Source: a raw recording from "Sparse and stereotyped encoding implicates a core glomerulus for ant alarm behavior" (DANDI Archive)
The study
The authors image odour-evoked calcium in the antennal lobe, the first smell centre of the brain, of living clonal raider ants (Ooceraea biroi). They ask how alarm pheromones are represented across glomeruli and how alike this is between individuals. The collection covers alarm pheromones, general odorants and a paraffin oil control.

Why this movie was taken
It is one trial of the bilateral imaging experiment. A 91-day-old transgenic worker (ObirOrco-QF2, 15xQUAS-GCaMP6s, ie1-DsRed) expresses GCaMP6s in olfactory sensory neurons, whose axons end in the glomeruli; brightness rises with calcium. The alarm pheromone 4-methyl-3-hexanol (48%) is given from 2.3 to 7.3 s. Two-photon volumes at 0.83 per second; 40 frames, 0 to 47.18 s. Both antennal lobes are in view, one above the other; right is anterior. Left panel: fluorescence, dim planes brightened. Right panel: largest dF/F among planes against the first two volumes, 0% or less black, +275% white; falls are not shown. Both panels project 8 of 33 planes (35-140 µm deep, 15 µm apart), so depth is lost and structures between planes may be missed. Sideways shifts were cancelled; movement or depth drift can still cause speckle, patches or bright edges. 0.77 µm per pixel; no bleaching correction.

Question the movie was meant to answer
Does calcium in the two antennal lobes change around the odour pulse, and if so where, when and how similarly on the two sides?

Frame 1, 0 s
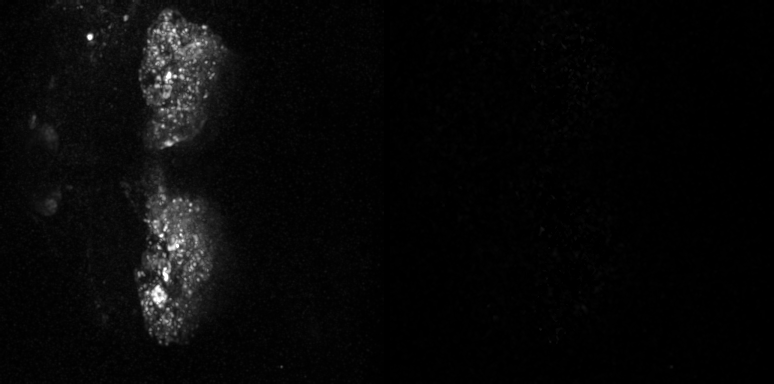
The two antennal lobes, one on each side of the brain midline, are at rest before the pheromone arrives. Each is a dense neuropil of glomeruli, where olfactory sensory neuron axons from the antenna synapse onto projection neurons and local interneurons. GCaMP6s, driven from the Orco promoter, is in the sensory neurons, so this movie reports the input to the lobe, while the downstream neurons are unlabelled. In insects generally, axons of neurons sharing a receptor converge on the same glomerulus; ants have hundreds of glomeruli, reflecting their expanded odorant receptor family. An odorant opens receptor–Orco channels in the antenna, spikes travel to the axon terminals, and calcium enters there. The experiment asks which glomeruli 4-methyl-3-hexanol recruits, and whether the left and right lobes match.

Both lobes already show grainy resting fluorescence, with a few brighter patches that differ between sides. These probably reflect uneven sensor expression, axon density or resting calcium, and cannot be read as odour responses. The faint paired structures posterior to the lobes are of uncertain identity. The dF/F map is almost empty, as expected because this volume helps define the baseline, so silence here is not independent evidence that the neurons are inactive.

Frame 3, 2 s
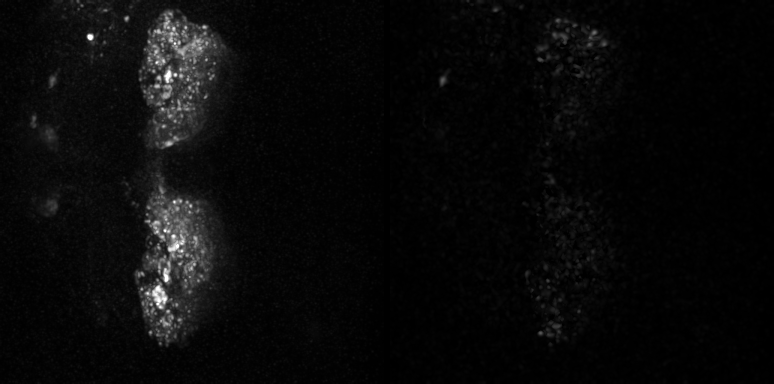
Neither antennal lobe shows a clear glomerular response yet. The pheromone valve opens at about 2.3 s, around the time this volume is collected. Vapour must still reach the antennae, open receptor–Orco channels and drive spikes to the axon terminals before slow GCaMP6s brightens, so little odour-driven signal is expected.

Both lobes do gain weak, widespread dF/F, about 10% on average and slightly stronger toward their lateral ends. It forms grains and small crescents rather than compact glomerulus-sized patches, and the resting pattern of bright glomeruli is almost unchanged. This is the first volume outside the baseline, where noise and tiny shifts first show up, and the same ant's paraffin oil trial has equally weak grain at this moment, so no calcium rise is needed to explain it. A small spindle-shaped structure posterior to one lobe, well outside the glomerular neuropil, also brightens. Its fluorescence had already doubled by 1 s, before the valve opened, so the pheromone cannot have started that rise; local depth drift or its own activity could have. A faint early calcium rise in the sensory axons cannot be excluded. A real response should grow into consistent, localised patches in the next volumes.

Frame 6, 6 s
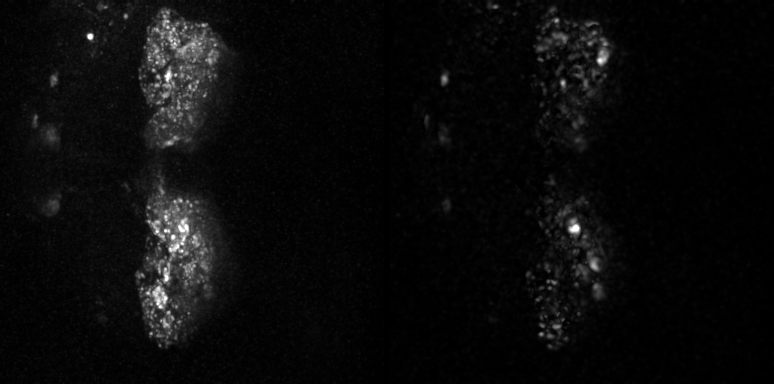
A small set of sensory-neuron terminals now responds to the pheromone in both lobes. Calcium rises in compact, glomerulus-sized patches, first faintly at about 5 s and then steeply by 6 s, with the pulse still on. In one lobe, a patch toward the midline responds most strongly and two others brighten along the anterior margin; in the other, the strongest patch is at the anterolateral edge, with weaker ones nearer the midline. The strongest patch also stands out in the fluorescence itself. The delay of roughly 2.5–3.5 s after valve opening probably combines vapour transport, spiking and slow GCaMP6s brightening.

Most of the neuropil shows no comparable focal rise, suggesting that few receptor types are strongly recruited. Onset is bilateral, within one volume. Some patches lie at roughly mirror-image positions, but their strengths differ; glomerular matching is unproven, since depth is lost and drift could differ between sides. Lateral speckle and the brightening posterior structures still suggest movement.

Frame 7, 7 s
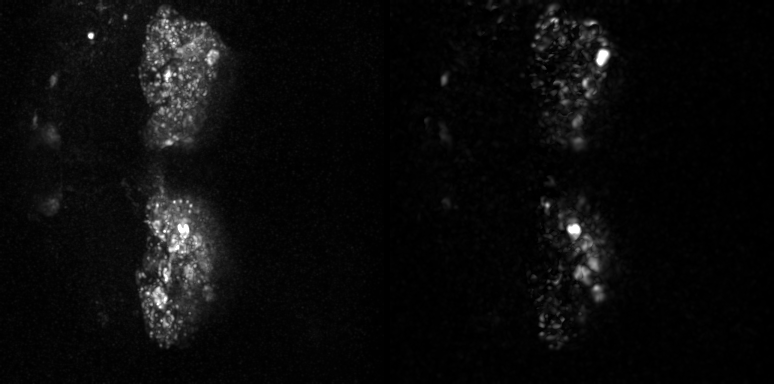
The pheromone-driven calcium rise is still building in sensory axon terminals of both lobes as the pulse nears its end, with no sign yet of the input adapting. The same patches strengthen in place: the anterolateral one in one lobe now stands out in raw fluorescence, and the strongest in the other lobe, toward the midline, enlarges. Both reach the top of the dF/F scale, so their true peaks cannot be compared. Continued receptor-driven spiking probably sustains calcium entry, although slow GCaMP6s would also lag behind it.

Weaker patches sharpen along the anterior side of each lobe, including two near the midline in the lobe with the strong anterolateral response. The two sides now look more alike as a sparse anterior band, but their strength ranking still differs, perhaps through sampling depth. The posterior structures fade while the glomerular patches grow, so their signal follows a different course and fits drift better than odour input.

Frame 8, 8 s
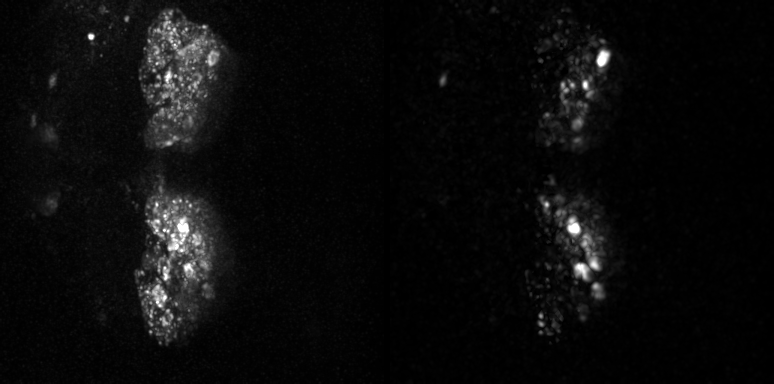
The sensory axon terminals keep their pheromone-driven calcium high about a second after the valve closes, and some glomerulus-sized patches are still rising. In the lobe with the strong patch toward the midline, the anterior patches lateral to it brighten clearly, and a smaller one appears on its medial side. Residual vapour, continued receptor-driven spiking and slow GCaMP6s decay could each carry the signal past the pulse; this volume cannot separate them. The strongest patch in each lobe remains at the top of the scale, so a further rise or early fall there would be hidden.

The other lobe gains several small patches behind its anterior margin, while its most medial patch weakens slightly, so the terminals do not all follow one time course. The new patches could be later-recruited or more weakly driven glomeruli. However, the lateral speckle subsides at the same moment, suggesting that the tissue moved again, so they need to persist in place before counting as input.

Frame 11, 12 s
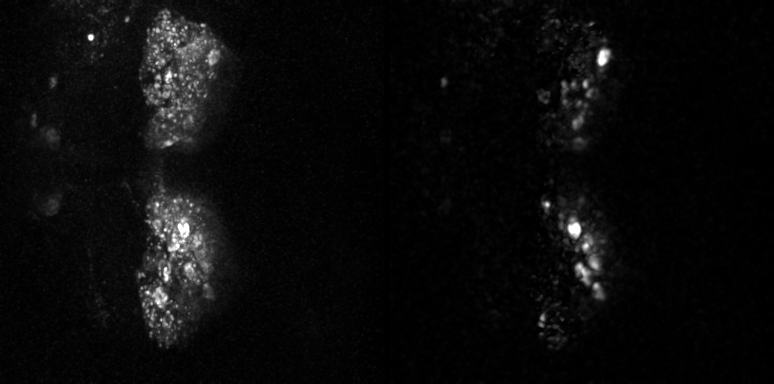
The sensory axon terminals hold calcium high in the strongest patch of each lobe nearly 5 s after the valve closes, while some weaker inputs begin to decline. The two strongest patches remain at the top of the scale, so their own decay could be hidden. In the lobe with the strong patch toward the midline, the anterior patches lateral to it dim by 12 s, but a small one beside it sharpens. Decay is therefore uneven, perhaps because receptor types differ in sensitivity or offset while vapour lingers; slow GCaMP6s decay probably prolongs all of them.

Several small patches behind the other lobe's anterior margin persist in place, which makes weak odour input more likely than movement alone. By contrast, speckle spreads through both lobes at 10 s and then subsides, and the outlines left at the posterior and lateral edges at 12 s fit displaced tissue. The recruited set stays sparse and bilateral, with no clear spread to new glomeruli.

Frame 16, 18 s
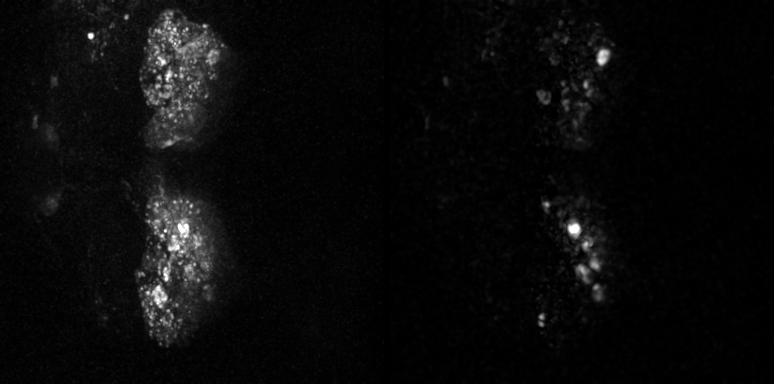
Calcium in the recruited sensory terminals is now declining slowly on both sides, without new glomeruli joining. The anterolateral patch in one lobe, long at the top of the dF/F scale, drops visibly below it by 18 s. The strongest patch in the other lobe, toward the midline, stays saturated, but its anterior neighbours dim gradually in place. This does not prove that the two sides decay at different rates, because the hidden peaks may have differed.

Signal nearly 11 s after valve closure probably outlasts GCaMP6s decay alone; lingering vapour, continued receptor-driven spiking or slow calcium clearance could contribute. Weaker inputs behind the anterior margin of the first lobe fade most, as expected if they started nearer the detection limit.

A ring-like patch at that lobe's posterior edge does not share this decline, and speckle comes and goes around it, so displaced tissue explains it better than odour input. A paired spot at the other lobe's posterolateral edge also persists and remains ambiguous.

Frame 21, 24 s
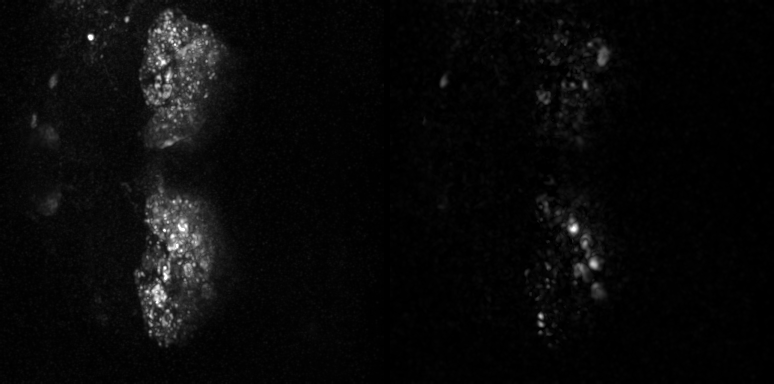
Calcium in the recruited sensory terminals keeps falling in both lobes, about 17 s after the valve closed. The anterolateral patch in one lobe fades steadily to a modest dF/F. The strongest patch in the other, toward the midline, shrinks to a small bright core and dims in raw fluorescence, so its decline is now visible too. Both sides are therefore recovering, though the earlier clipping still prevents comparing their rates. The slow return probably reflects weakening receptor drive and calcium clearance, stretched by GCaMP6s.

The weaker anterior patches lateral to that midline-side patch fade less evenly, and one brightens at 24 s. Speckle increases in the same lobe at that moment, so displaced tissue is likelier than renewed input. The spindle-shaped structure posterior to the first lobe brightens gradually as the glomeruli decline, again favouring drift, although its own activity cannot be excluded. The paired spot at the posterolateral edge persists without matching decay, making odour input less convincing there.

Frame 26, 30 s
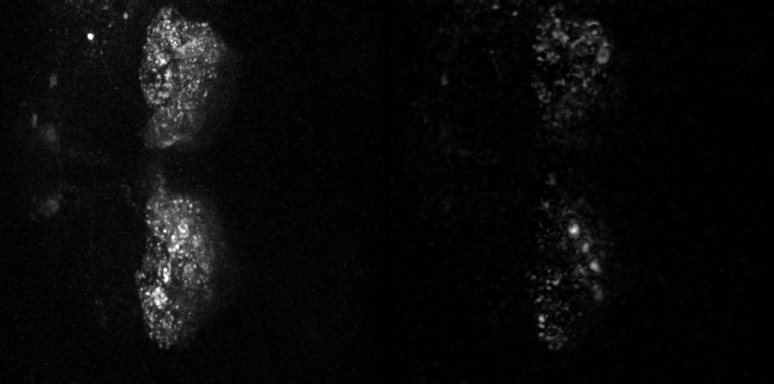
Calcium in the recruited sensory terminals keeps falling slowly about 23 s after the valve closed, with no convincing second response. The midline-side patch in one lobe keeps a bright core but loses some signal, and the anterior patches lateral to it become smaller and dimmer. The other lobe's anterolateral patch is weaker and by 30 s looks partly hollow, so displacement probably distorts its decay. Small residual receptor drive or slow calcium clearance could sustain what remains.

The widespread dF/F in the lobe with the anterolateral patch is unlikely to be new odour input. It rises at 25 s, nearly clears at 27 s and returns from 28 s as grains and curved outlines, while raw fluorescence shows no matching gain. Brain movement, perhaps from the ant's own activity, explains this better. The other lobe's anterior patch that brightened at 24 s dims, rises at 28 s and dims again, strengthening the displacement reading. The posterior spindle also fades.

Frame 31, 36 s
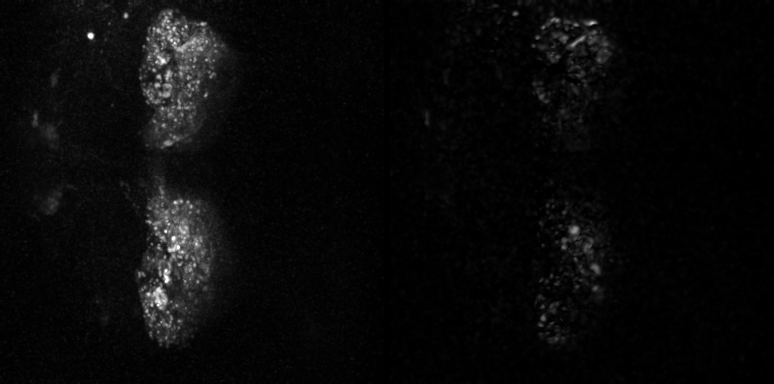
The recruited sensory terminals are still recovering about 29 s after the valve closed, and calcium in one lobe is not yet close to rest. The midline-side patch still holds about 120% dF/F at 36 s, down from about 160% at 31 s, while its anterior neighbours dim toward the surrounding speckle. The other lobe's anterolateral patch falls to roughly 50–60%, a faint blur barely separable from that background. Weak residual drive or slow calcium clearance probably sustains the tail, although a changed focal plane could contribute to the difference between the sides.

Grainy dF/F spreads through both lobes from 31 to 34 s, clears at 35 s and partly returns at 36 s, with a sharp streak in the anterolateral lobe. The midline-side patch declines almost steadily through this, but two of its anterior neighbours change in opposite directions: the nearer one is weak at 33 s and brighter at 35 s, when the farther one has dropped. This opposite course suggests that the terminals shifted relative to the imaged planes, rather than firing again. The posterolateral spot also weakens by 36 s, out of step with the early glomerular decay, so it still lacks good support as odour input.

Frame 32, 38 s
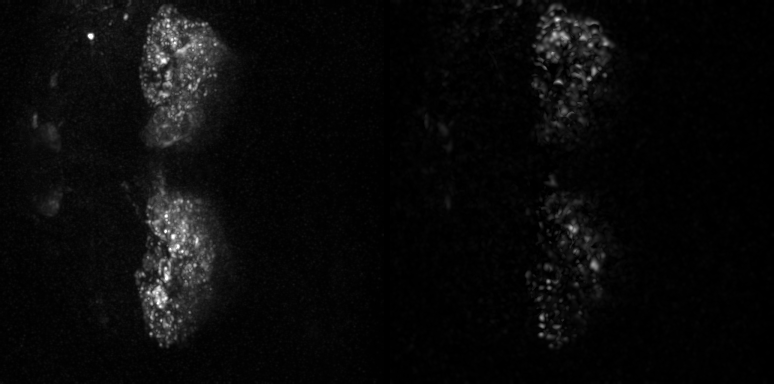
The brain most likely moves here, and there is no convincing sign that the sensory terminals fire again, some 30 s after the pheromone valve closed. Between 36 and 38 s, dF/F rises across both lobes, most strongly in the lobe that had the anterolateral response. It takes the form of grains and crescents spread over the neuropil, not the sparse anterior set the pheromone recruited. The anatomy changes too: the medial end of that lobe shows rounded outlines that were not visible at 36 s, and faint signal appears in the posterior structures and at the other lobe's medial edge, outside the glomeruli. A shift in depth, perhaps from the ant's own muscle activity, explains all of these together.

The midline-side patch keeps a small core, now less compact, and one anterior neighbour brightens slightly, probably through the same displacement. The anterolateral patch can no longer be separated from the speckle, so its return to rest cannot be timed.

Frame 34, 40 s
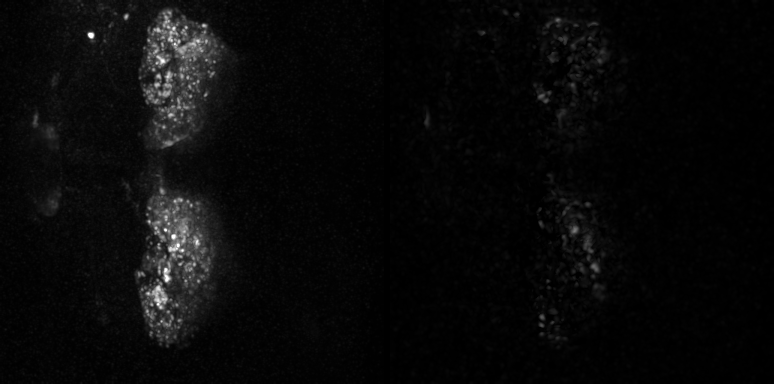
The brain probably moves back toward its baseline depth, and the broad dF/F of 38 s disappears without leaving any lasting change in the sensory terminals. The grains and crescents weaken by 39 s and fall further by 40 s, most clearly in the lobe that had the anterolateral response. The rounded outlines at that lobe's medial end are lost at the same time. A fall in calcium could also be this fast, but it would not change the anatomy, so displacement remains the better explanation.

With the speckle lower, the midline-side patch of the other lobe still shows a small, dim core, and its anterior neighbours a faint trace, some 33 s after the valve closed. A slow calcium tail or an incomplete return of the focal plane could leave this residue. No compact signal remains at the anterolateral site, so that input is probably near rest. A spot at that lobe's posterior edge sharpens while the rest dims, which fits shifted tissue better than renewed odour input.

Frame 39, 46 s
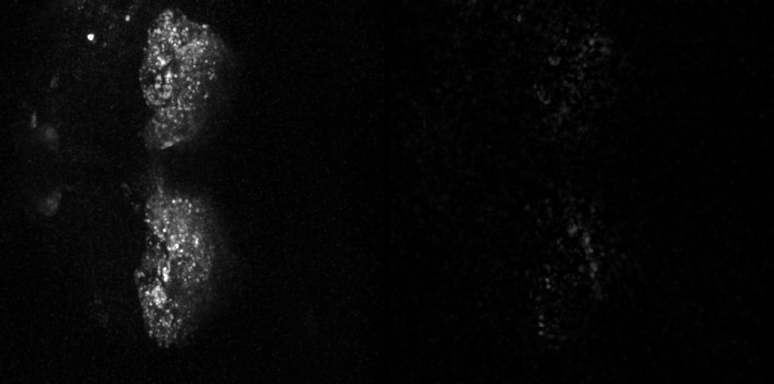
The sensory terminals settle close to rest on both sides, leaving a faint trace in one lobe about 39 s after the valve closed. That lobe's midline-side patch falls from about 70% dF/F at 41 s to roughly 30–50% from 42 s on, and with the anterior patches lateral to it forms a dim row along the anterior margin. The row stays in place at 42–46 s while the surrounding speckle falls. This persistence favours a small calcium tail in pheromone-recruited terminals, perhaps from lingering vapour or slow clearance, over displacement alone. The lobes' overall fluorescence is now about 5% below its starting level, so bleaching may contribute to the late decline.

Brief brain movements probably continue. The texture of both lobes changes abruptly at 41 s and again by 42 s, although the speckle as a whole does not strengthen. A thin structure posterior to the lobes, nearer the midline than the spindle seen earlier, vanishes from the dF/F map at 41 s, returns at 42 s and is nearly gone by 46 s; the spindle itself shows almost no rise now. Small spots at the lobes' medial ends also come and go, so they are not convincing new input. The other lobe shows no distinct anterolateral patch. The initial response was sparse and bilateral, but clipping and movement prevent a fair comparison of the two recoveries.

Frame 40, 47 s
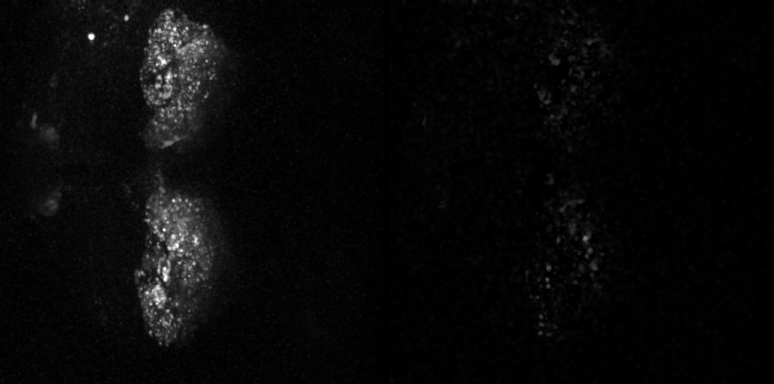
The sensory terminals end the recording close to rest, and the last volume brings no renewed input. The neuropil looks almost the same as in the volume before, so the tissue is nearly still here. The few changes are small: weak dF/F grains in both lobes, a curved streak near the medial end of the lobe that had the midline-side patch, and a small crescent in the gap between the lobes. The thin posterior structure nearer the midline also faintly returns, and a patch at the other lobe's posterior edge sharpens. Scattered signal inside and outside the glomeruli, without matching brightening of the neuropil, fits noise or a very slight shift rather than firing.

The dim anterior row breaks into separate grains, one brighter than before, so any remaining calcium tail can no longer be separated from background about 40 s after the valve closed. Across the trial, the pheromone drove a sparse, bilateral input that decayed over tens of seconds. Whether the two sides recruited the same glomeruli, or recovered equally, remains unresolved here.

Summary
Olfactory sensory neurons carry odour signals from the antenna to glomeruli in the antennal lobe. Here their terminals report calcium through GCaMP6s, so the movie shows sensory input, not the output of projection neurons. Neither lobe showed a focal response before the pulse. The pheromone (2.3–7.3 s) raised calcium in a sparse set of glomerulus-sized patches, faintly at about 5 s and steeply by 6 s. By 7 s they formed a band along the anterior side of each lobe, with the strongest patch anterolateral in one lobe and toward the midline in the other. Some patches were still rising at 8 s, after the valve closed. The strongest stayed at the top of the scale at 12 s, and decline was visible in one lobe by 18 s and in both by 24 s. The midline-side patch still held about 120% dF/F at 36 s, and weak traces lasted into the 40s in that lobe. Vapour, continued spiking, calcium clearance and the sensor could all prolong the signal. Brain movement probably caused much of the widespread speckle, including the abrupt change at 38 s.

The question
The movie answers this largely. Calcium does change around the pulse: the compact patches are absent at 0 s, strong at 7 s, reduced at 24 s and nearly gone at 47 s. They lie mainly along the anterior side of both lobes and begin together within one volume (about 1.2 s). In the same ant's paraffin oil trial the two strongest sites stay below about 50% dF/F, against 275% or more here, although speckle and the posterior spindle's brightening also occur there. The response therefore needs the odorant, while those other signals do not. A second pheromone trial in this ant recruits the same places on both sides. This fits other work, in which alarm pheromones activate only a few of about 500 glomeruli (PMC11265976). The sides share sparse, anterior recruitment but differ in which patch is strongest and in how long a trace remains visible; in the second trial the two strongest patches fade more alike, so the unequal recovery may come from movement. Whether the two lobes recruited matching glomeruli is unresolved, because depth is lost. Clipping and movement prevent a fair comparison of peaks and recovery.

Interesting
1. The terminals stay bright for tens of seconds, probably longer than GCaMP6s alone would allow. Lingering vapour, persistent receptor firing or slow clearance could keep an alarm signal present after its source has gone. I am fairly sure of the slow decay, which the second trial repeats, but unsure of its cause. Measuring vapour with a photoionisation detector while recording antennal spikes would separate these.

2. Patches follow different time courses: at 12 s some anterior patches dim while a small neighbour of the midline-side patch is still strengthening. In the second trial that neighbour again holds its signal at 12 s while the others fall. Receptors may differ in sensitivity or offset, or local interneurons may inhibit some terminals presynaptically, as GABA receptors on sensory terminals do in Drosophila (PMC4994068). Confidence is moderate for the early difference but low after about 20 s, when neighbouring patches rise and fall in opposition with the speckle. Trials across concentrations, with motion-corrected volumes and GABA receptor blockers, would test this.

3. The strongest patch sits in different places in the two lobes, and does so again in the second trial, so chance movement in one recording is unlikely to explain it. Unequal antennal exposure, sensor expression or sampling depth, or true asymmetry, could. Confidence in a biological difference is still low. Stimulating each antenna separately and matching glomeruli in three dimensions across ants would test it.

